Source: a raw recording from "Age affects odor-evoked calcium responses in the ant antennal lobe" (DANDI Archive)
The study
The authors image the antennal lobe of living clonal raider ants (Ooceraea biroi) during odour delivery, to ask whether odour coding differs between young, nurse-like ants (about two weeks old) and older, forager-like ants (about two months old). Five general odorants and two alarm pheromones were given at 3% or 48% in paraffin oil.

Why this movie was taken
It is one recording of many in that comparison, not chosen for what it shows. A 61-day-old worker (clonal line B; ie1-DsRed, ObirOrco-QF2, 15xQUAS-GCaMP6s) is given 48% isopropanol, a general odorant, triggered from 2.4 to 7.4 s. GCaMP6s reports calcium in Orco-positive olfactory sensory axons in the glomeruli. Two-photon, right antennal lobe; up is lateral, right anterior, though the picture may be rotated or mirrored. Top row: mean of 4 planes 25-70 µm deep; bottom: 4 planes 85-130 µm deep; other glomeruli are missed. Left: fluorescence, contrast set separately per row. Right: dF/F against the first 3 volumes (dark grey none, brighter a rise, black a fall). 40 volumes, 1.21 s apart, 0 to 47.18 s; 0.385 µm per pixel. Planes are aligned in x and y only: depth motion can give flicker or mottling, and bleaching slow dimming.

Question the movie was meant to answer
Does calcium in the glomeruli change around the isopropanol stimulus in this older ant, and if so where, when and for how long?

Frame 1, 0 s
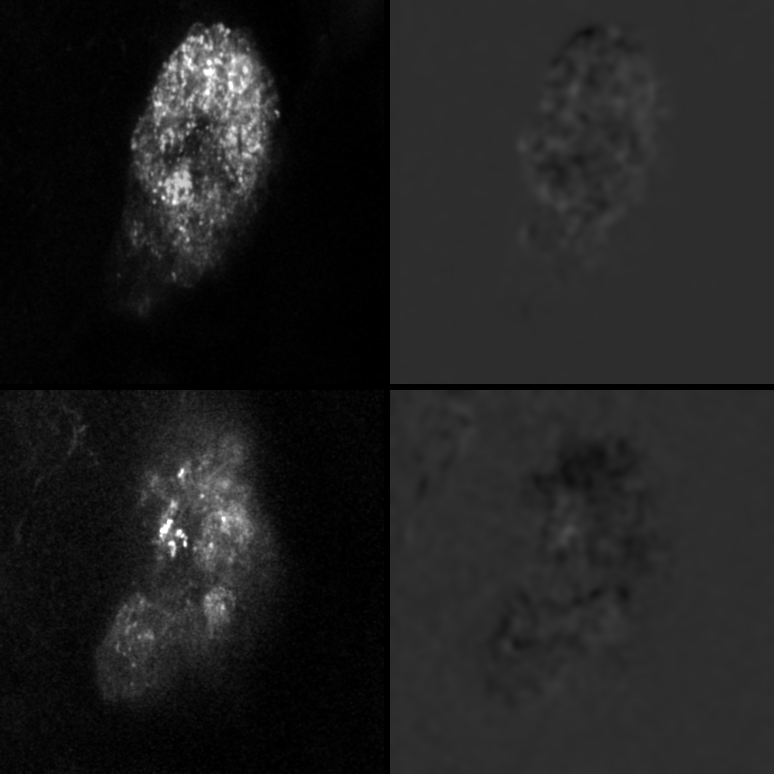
The antennal lobe is the ant's first olfactory relay, where axons of sensory neurons in the antenna end in glomeruli. Each neuron normally expresses one main odorant receptor plus the co-receptor Orco. Odour binding opens this receptor-Orco channel, the neuron spikes, and calcium enters its terminals through voltage-gated channels. Because neurons sharing a receptor generally converge on one glomerulus, an odour becomes a spatial pattern of active glomeruli. Here GCaMP6s reports the sensory input, not the unlabelled projection neurons or local interneurons. The test is whether isopropanol, a small alcohol at high concentration, recruits many glomeruli or few in a forager-aged worker.

No odour has been triggered yet, so the lobe is at rest. Sensory terminals already pack the shallow neuropil with granular fluorescence around a dimmer centre, probably core neuropil with few Orco-positive endings. Deeper, they form separate clusters: a compact glomerulus-like one, a larger, dimmer lobule at the nominally medial end, and a few very bright spots, possibly dense axon endings or indicator accumulations. Resting brightness mixes indicator amount, axon density and baseline calcium, so it does not rank activity. The faint dF/F mottling, with a darker patch in the deep lateral neuropil, lies within the baseline itself and fits slight depth motion; no glomerulus stands out as active.

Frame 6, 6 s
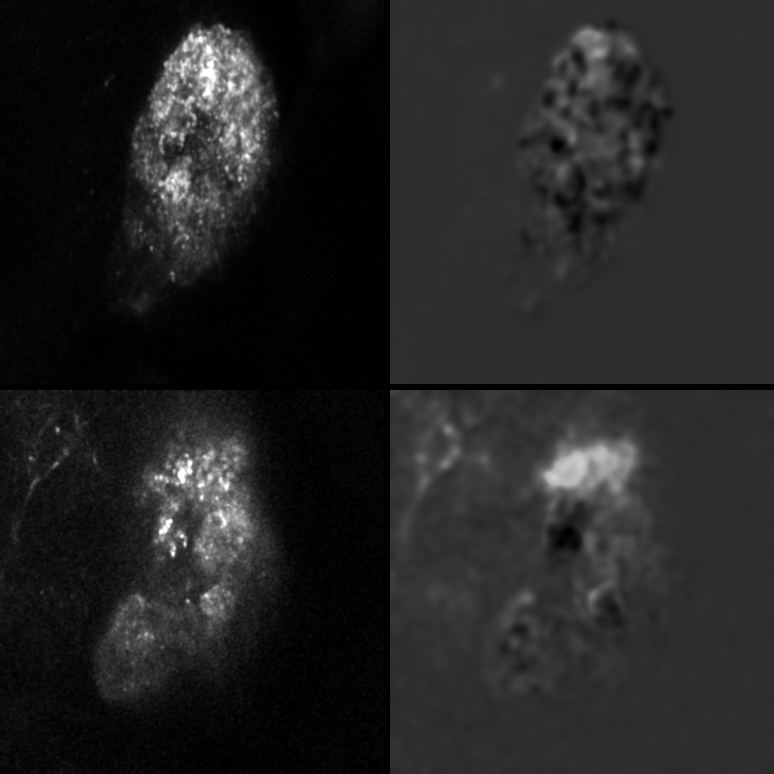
Isopropanol has probably begun to drive Orco-positive processes, and the clearest sign lies outside the lobe. Thin beaded fibres beside it brighten about two- to threefold within one volume at 5 s, some 2.4 s after the trigger, and remain bright at 6 s. The same beads and segments light up in place while the lobe's own structure is still close to baseline, so calcium entry fits better than a change of focus. The movie does not show which neurons these fibres belong to.

Sensory terminals in the deep lateral neuropil may be responding too. GCaMP6s there rises 15-20% by 4 to 5 s, then jumps to about 50% at 6 s as bright granules appear. A confined, odour-timed rise is what a small group of co-tuned glomeruli would give. The jump, however, coincides with coarse mottling throughout the shallow lobe, dimming at the very bright deep spots and paired rims on the compact glomerulus, so depth motion certainly contributes. The lateral end of the shallow neuropil also gains about a quarter, with the same doubt. The larger medial lobule shows only edge changes, so widespread recruitment is not supported.

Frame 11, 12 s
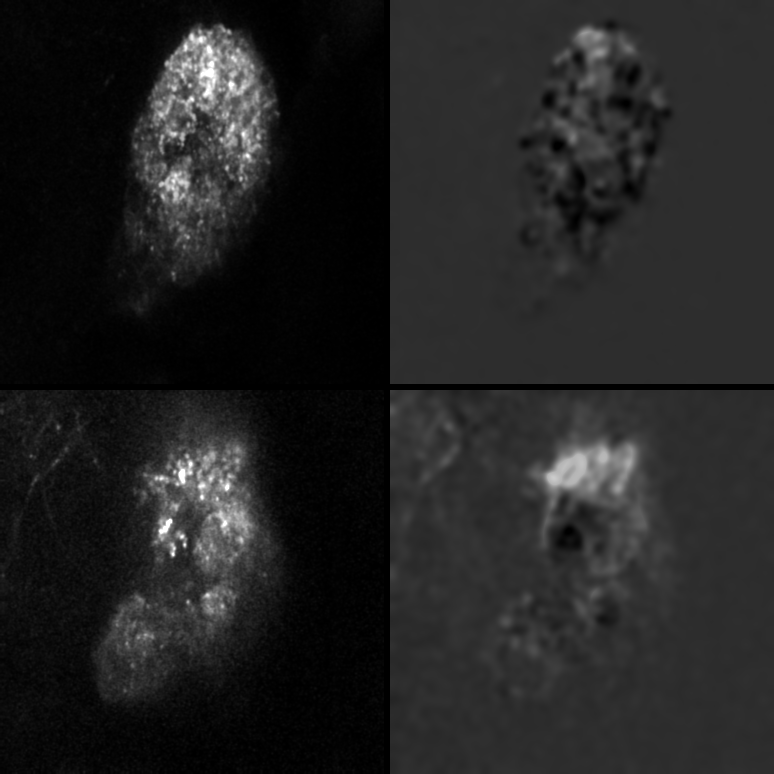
The fibres outside the lobe carry a calcium rise that outlasts the odour and fades gradually, while the deep lateral signal mixes a probable response with tissue moving through focus. The same fibre segments stay well above baseline at 10 s, when the lobe briefly returns close to its starting depth, and are fading by 12 s. A focus change should have reversed with the lobe, so firing followed by calcium clearance is the better reading.

In the deep lateral neuropil, GCaMP6s peaks about 60% above baseline at 8 s, drops to 25% at 10 s, then rebounds to about 45% by 11 to 12 s, although the trigger ended at 7.4 s. The dark area over the neighbouring bright spots nearly vanishes and returns in step, so the brain probably moves back toward its baseline depth and out again, perhaps with a muscle contraction in the head. Movement therefore explains the dip and rebound, but the patch is still raised at 10 s, when the motion signature is weakest, so some terminal calcium is likely. The anterior deep neuropil keeps only a faint, diffuse rise of about 10%, too slight to call activity, and the medial lobule shows only mottling.

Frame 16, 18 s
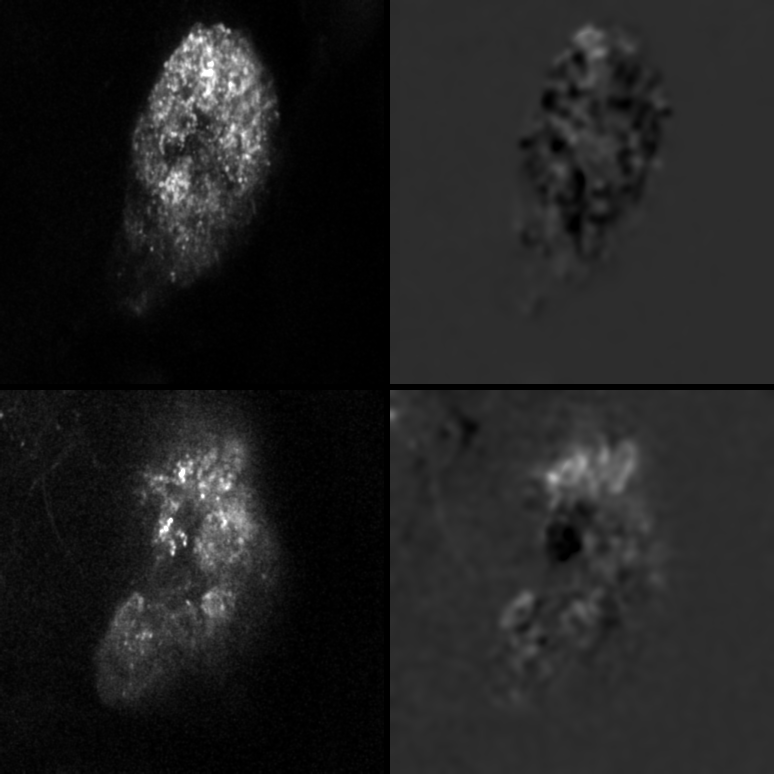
The sensory terminals show no clear new calcium response 5 to 11 s after the trigger ended; the earlier rise is fading while the lobe still moves through the imaging depth. GCaMP6s in the deep lateral patch is strong at 12 to 13 s, drops at 15 s, rebounds at 16 s and weakens again by 18 s. The dimming over the neighbouring bright spots shrinks at the same 15 s dip, then returns, repeating the coupled excursion seen at 10 s.

The coupling is imperfect, however: by 18 s the patch is weaker than at 13 s although the dark area remains deep. Slowly clearing calcium could explain that loss, but so could a tilt or a different resting depth.

The medial lobule gains a slightly brighter lateral rim from 16 s, mixed with dark mottling and without a rise in its overall signal, so its terminals have probably shifted in focus rather than responded late. The fibres that lit up with the odour return to baseline by about 14 s, as expected of clearing calcium, and then sink below it. Different fibre segments become visible meanwhile, so this later loss is a change of depth.

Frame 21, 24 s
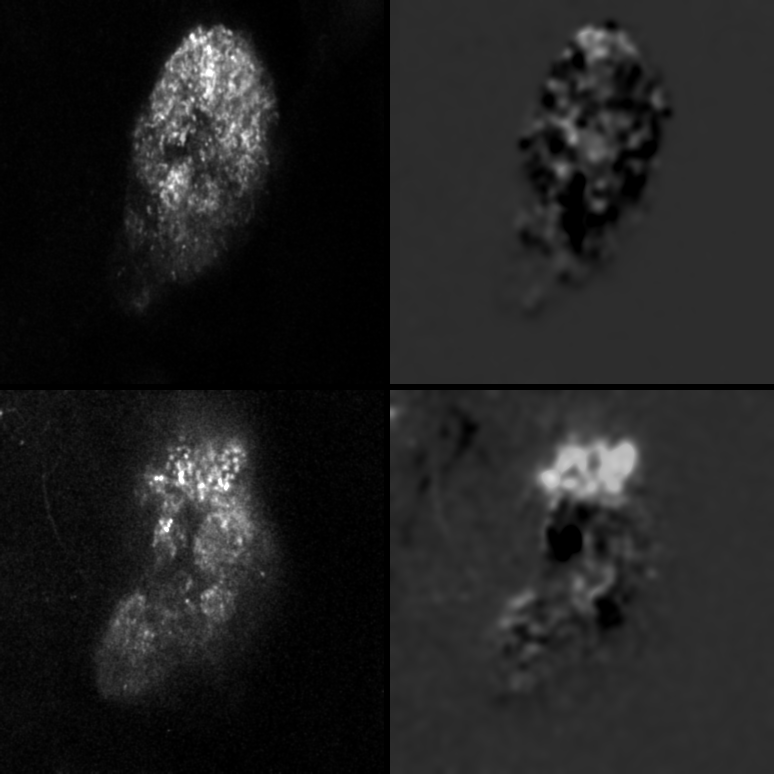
The lobe seems to be settling into a new depth, further from its starting position, rather than its sensory terminals answering isopropanol. GCaMP6s in the deep lateral patch rises at 19 s, dips at 21 s, then climbs, with a small dip at 23 s, to exceed its 18 s level well over ten seconds after the trigger ended. As it climbs, densely granular terminals resembling the shallow neuropil fill that region, while the very bright spots beside it fade. The compact glomerulus gains a bright lateral rim and a dark anterior-medial edge, and shallow mottling deepens, all without the lobe's outline changing much.

Late or spontaneous firing could raise the patch, but would not readily explain these matched losses. The regrowth also weakens my suggestion at 18 s that slowly clearing calcium sustained it. The medial lobule loses internal granules and shows only mixed mottling, so no glomerulus shows a clear response, though a small one could be masked.

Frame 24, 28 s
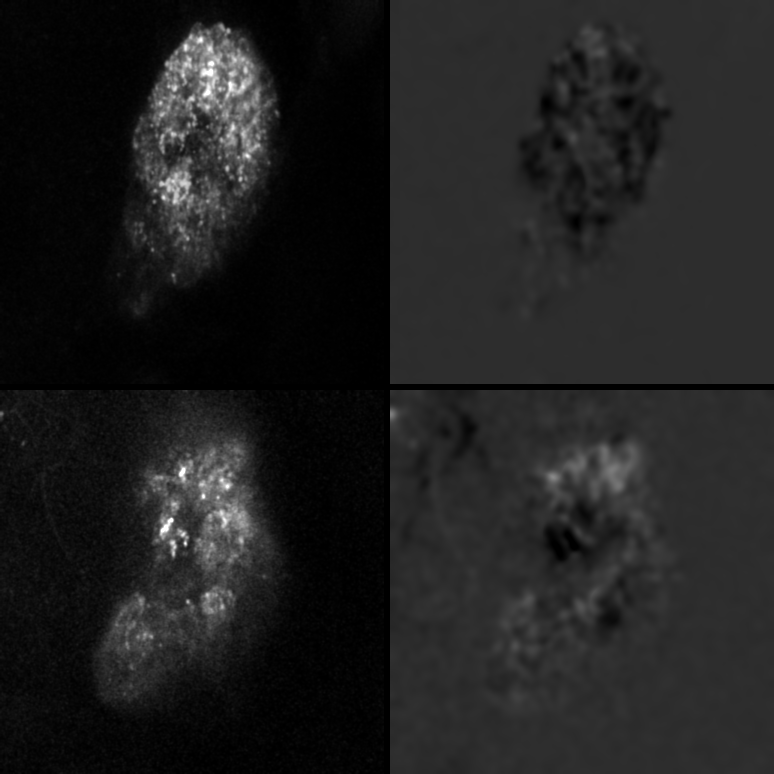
The antennal lobe is returning toward its starting depth, and the sensory terminals show no odour-related rise some 20 s after the trigger ended. GCaMP6s in the deep lateral patch loses most of its excess within one volume, by 25 s, then stays weak. Calcium clearance reported by the slow GCaMP6s could contribute, but would not restore tissue structure: the very bright spots beside the patch regain part of their brightness and the compact glomerulus becomes crisper again as the dense granules leave. This corrects my 24 s suggestion that the lobe was settling further away.

The spots recover more gradually than the patch drops, and are still about 16% below baseline at 28 s, so the lobe may be tilting as well as moving in depth. The coarse shallow mottling shrinks to mild, widespread dimming, probably from residual displacement and some bleaching; falling calcium cannot be excluded. The medial lobule has only faint speckled brightening, so with motion reduced, no glomerulus shows a sustained response.

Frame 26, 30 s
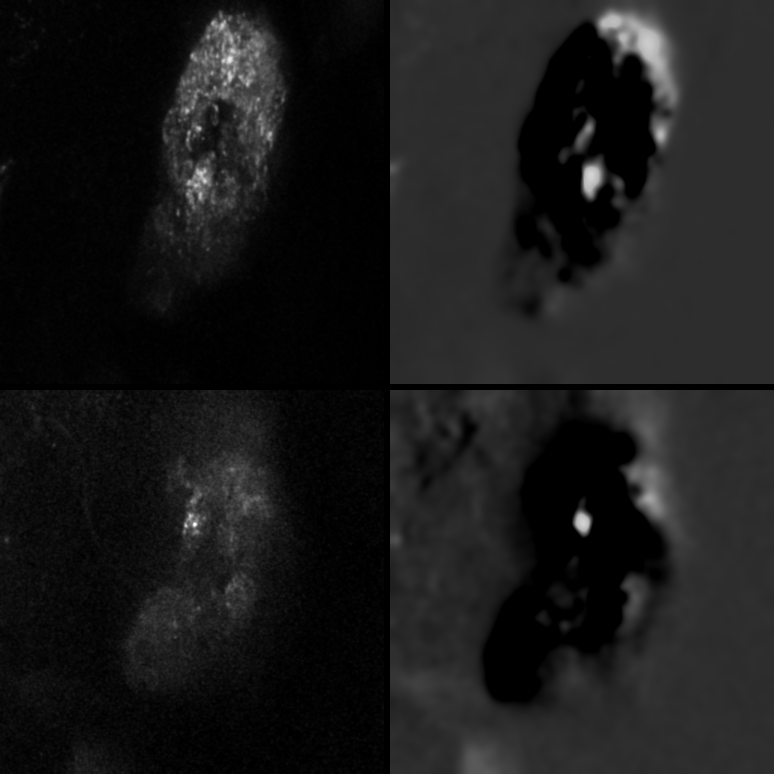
The brain makes an abrupt movement within one volume, and this explains nearly all the apparent signal change, some 23 s after the odour trigger ended. At 29 s the lobe is still near its starting depth: the deep lateral excess keeps fading and the medial lobule turns from faint brightening to mild dimming. By 30 s the shallow neuropil and the deep glomeruli have moved together by about 8-10 µm anteriorly and up to 4 µm laterally, beyond what alignment corrected. dF/F therefore falls where terminals used to lie and rises along the anterior edge they now occupy; the small bright islands are dense terminals carried into formerly dim positions.

The lobe also changes depth or tilts, since its dim core widens, granules look streaked and the deep glomeruli lose brightness and detail. Simultaneous inhibition would not displace anatomy. A muscle contraction is the likely cause, but nothing ties it to isopropanol. Calcium cannot be read in this volume.

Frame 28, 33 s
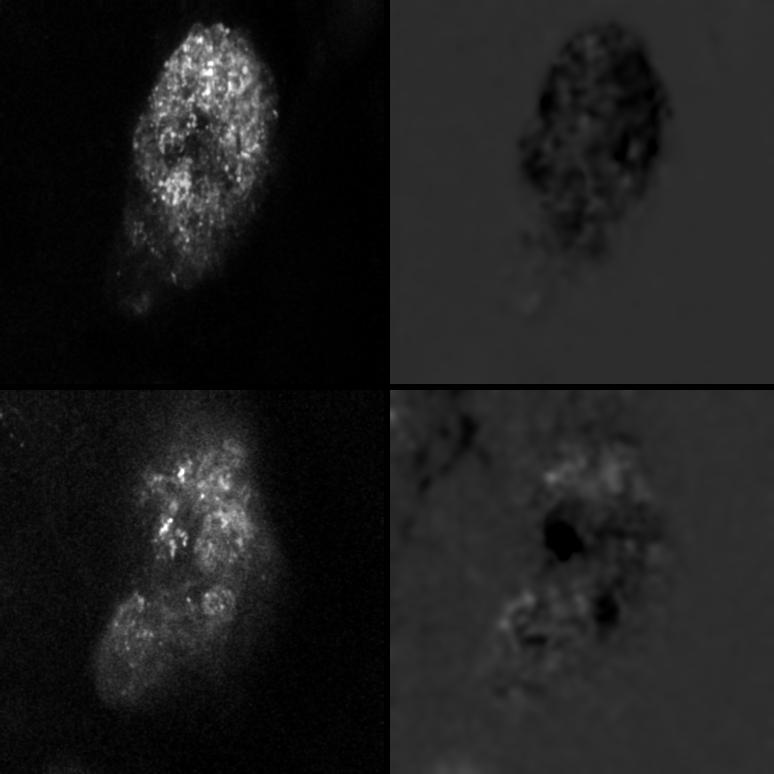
The brain springs back almost to its starting position, so the terminals' apparent loss of signal at 30 s was displacement, not inhibition, injury or bleaching. The return reaches the two depths at different moments: at 31 s the shallow neuropil is still held about 9 µm anteriorly, while the compact glomerulus and bright spots are already back near their places, dimmer and blurred. If deep planes are scanned later in each volume, the release fell partway through this one, and a mixture of displaced and returned planes would explain the medial lobule's smeared position. By 33 s the sideways shift is gone everywhere, and the shallow neuropil has its granules back with only mottled dimming. A contraction held for one to two seconds and then released would fit, though no muscle is visible.

The return is incomplete in depth. The very bright deep spots and the compact glomerulus remain below baseline, while the deep lateral neuropil and the medial lobule's lateral rim are slightly raised, much as in the earlier excursions. That matched pattern argues against new calcium entry some 25 s after the trigger ended, although a weak response could still be hidden.

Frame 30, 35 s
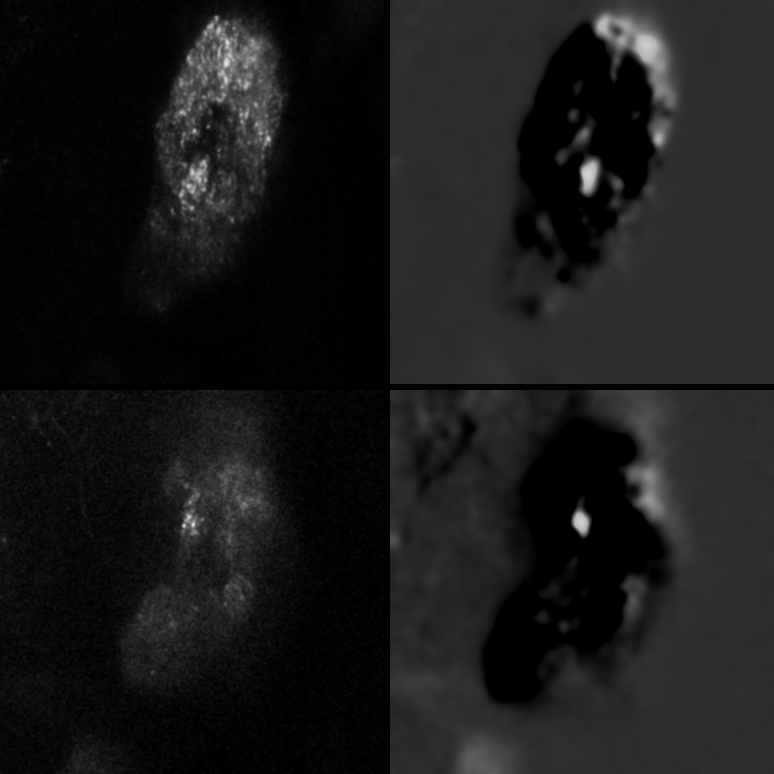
The brain is pulled anteriorly a second time, about 5 s after the first jerk and nearly 28 s after the odour trigger ended. At 34 s the lobe still lies near its starting position, with the compact glomerulus only slightly dimmer. Within the next volume, the shallow neuropil, compact glomerulus and medial lobule shift together anteriorly and slightly laterally. The small bright islands in dF/F are again dense terminals carried into formerly dim places.

Depth or tilt changes too: the displaced deep glomeruli are dimmer and the medial lobule loses its granules, while the shallow dim core widens. The close match to 30 s suggests that the same muscles contracted again, perhaps those moving the antennae, mouthparts or foregut, though none is visible. Two jerks do not establish a rhythm, and their lateness gives no link to isopropanol. The near-total darkening is therefore not evidence of terminal inhibition, and calcium is again unreadable.

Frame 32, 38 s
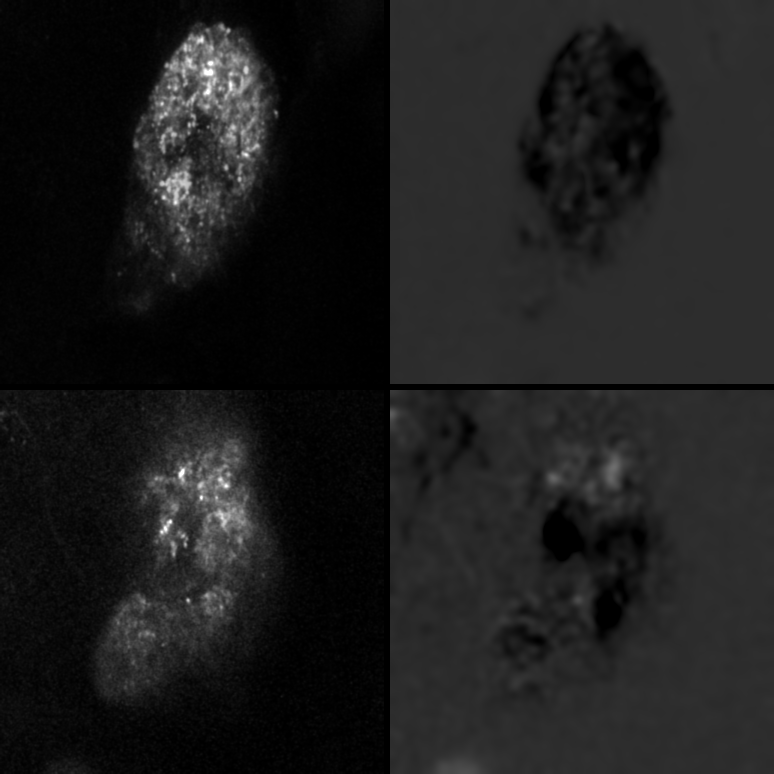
The brain springs back from its second jerk within two volumes, about 30 s after the odour trigger ended. At 36 s the shallow neuropil is still held about 8.5 µm anteriorly, while the deep glomeruli have begun to return, lying 5-7 µm forward and regaining a little brightness. As at 31 s, the deep glomeruli are further back toward rest than the shallow neuropil, which fits deep planes being scanned later, closer to the release; depth or tilt may be recovering as well. By 38 s the shallow neuropil, compact glomerulus and medial lobule are back near their starting places. A repeatable pull, held for one to two seconds and released against elastic tissue, would fit a stereotyped muscle contraction, though no muscle is visible.

The recovery of position and most of the signal rules out terminal inhibition as the main cause of the darkening. What remains matches the earlier depth offset: granular deep lateral terminals slightly raised, the bright spots and compact glomerulus about 30% below baseline. The medial lobule is mottled, and the shallow neuropil is about 17% dim, from residual displacement plus perhaps bleaching. No glomerulus shows a separable calcium response.

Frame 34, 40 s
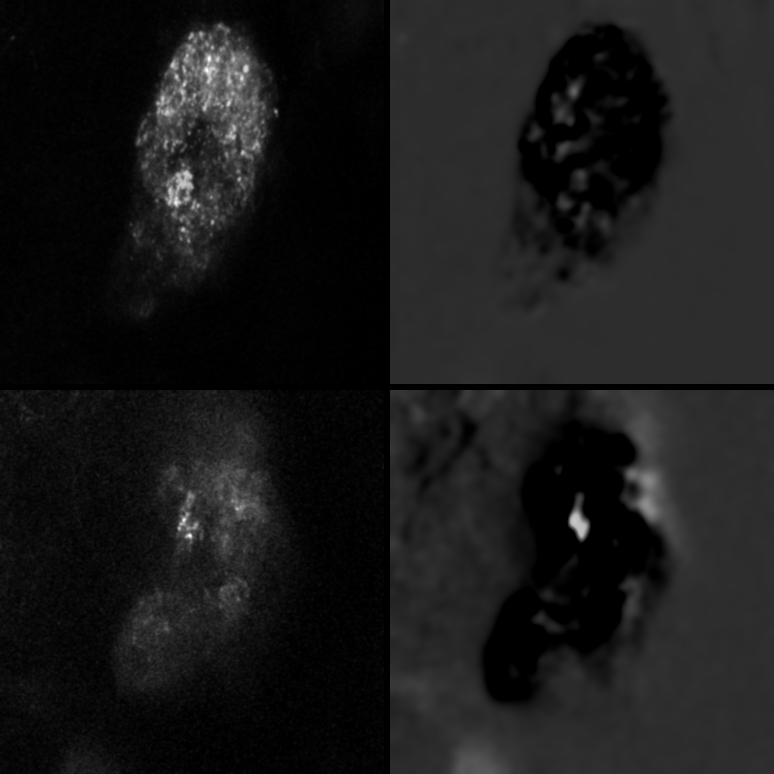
The brain jerks a third time, more than 32 s after the odour trigger ended, and the roughly 5 s spacing of the three jerks now hints at a rhythm, perhaps repeated contraction of foregut, antennal or mouthpart muscles. At 39 s the lobe is still near its resting place, though the deep lateral patch strengthens while the spots beside it stay dark, the familiar sign of depth drift.

Within the next volume the medial lobule and deep glomeruli move anteriorly, dim sharply and lose their granules. The bright spots keep much of their brightness as a streak carried into formerly dim neuropil, so its strong dF/F is displacement, not a firing glomerulus. The shallow outline barely moves this time, yet its granules rearrange and its dim core widens, implying mainly a depth change or tilt there. If shallow and deep planes were scanned at different moments, the jerk may have begun mid-volume. Calcium is again unreadable, and the widespread darkening is not terminal inhibition.

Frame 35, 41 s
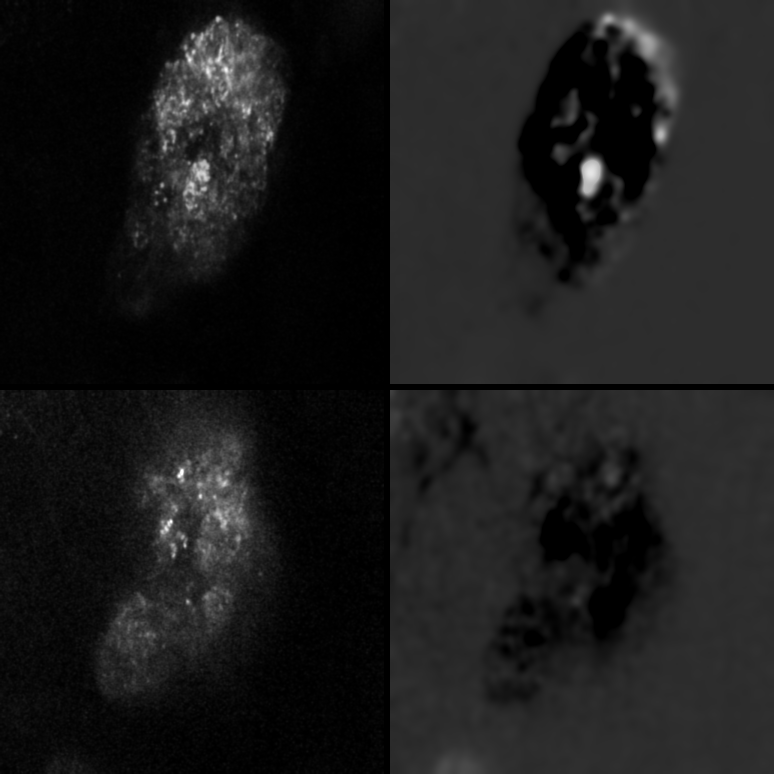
The third jerk passes through the lobe's two depths out of step, about 34 s after the odour trigger ended. The shallow neuropil now shifts about 5 µm anteriorly and 3 µm laterally, while the deep glomeruli are already back near their resting places, the reverse of 40 s. If shallow planes are scanned first in each volume, one pull that began midway through the last volume and released midway through this one would explain both, and the deep tissue also led the return at 31 s. The contraction would then last roughly a second, though real shear between depths remains possible. This suggests the shallow outline barely moved at 40 s because those planes were scanned before the main sideways pull.

The strong shallow dF/F spot is a dense terminal cluster carried into dim neuropil, and the bright anterior rim is the displaced edge. Deep granules and bright spots return, but the compact glomerulus and its lateral neighbours stay dim, probably from residual depth offset. The medial lobule is mottled and about 20% below baseline, and no glomerulus shows a separable calcium rise.

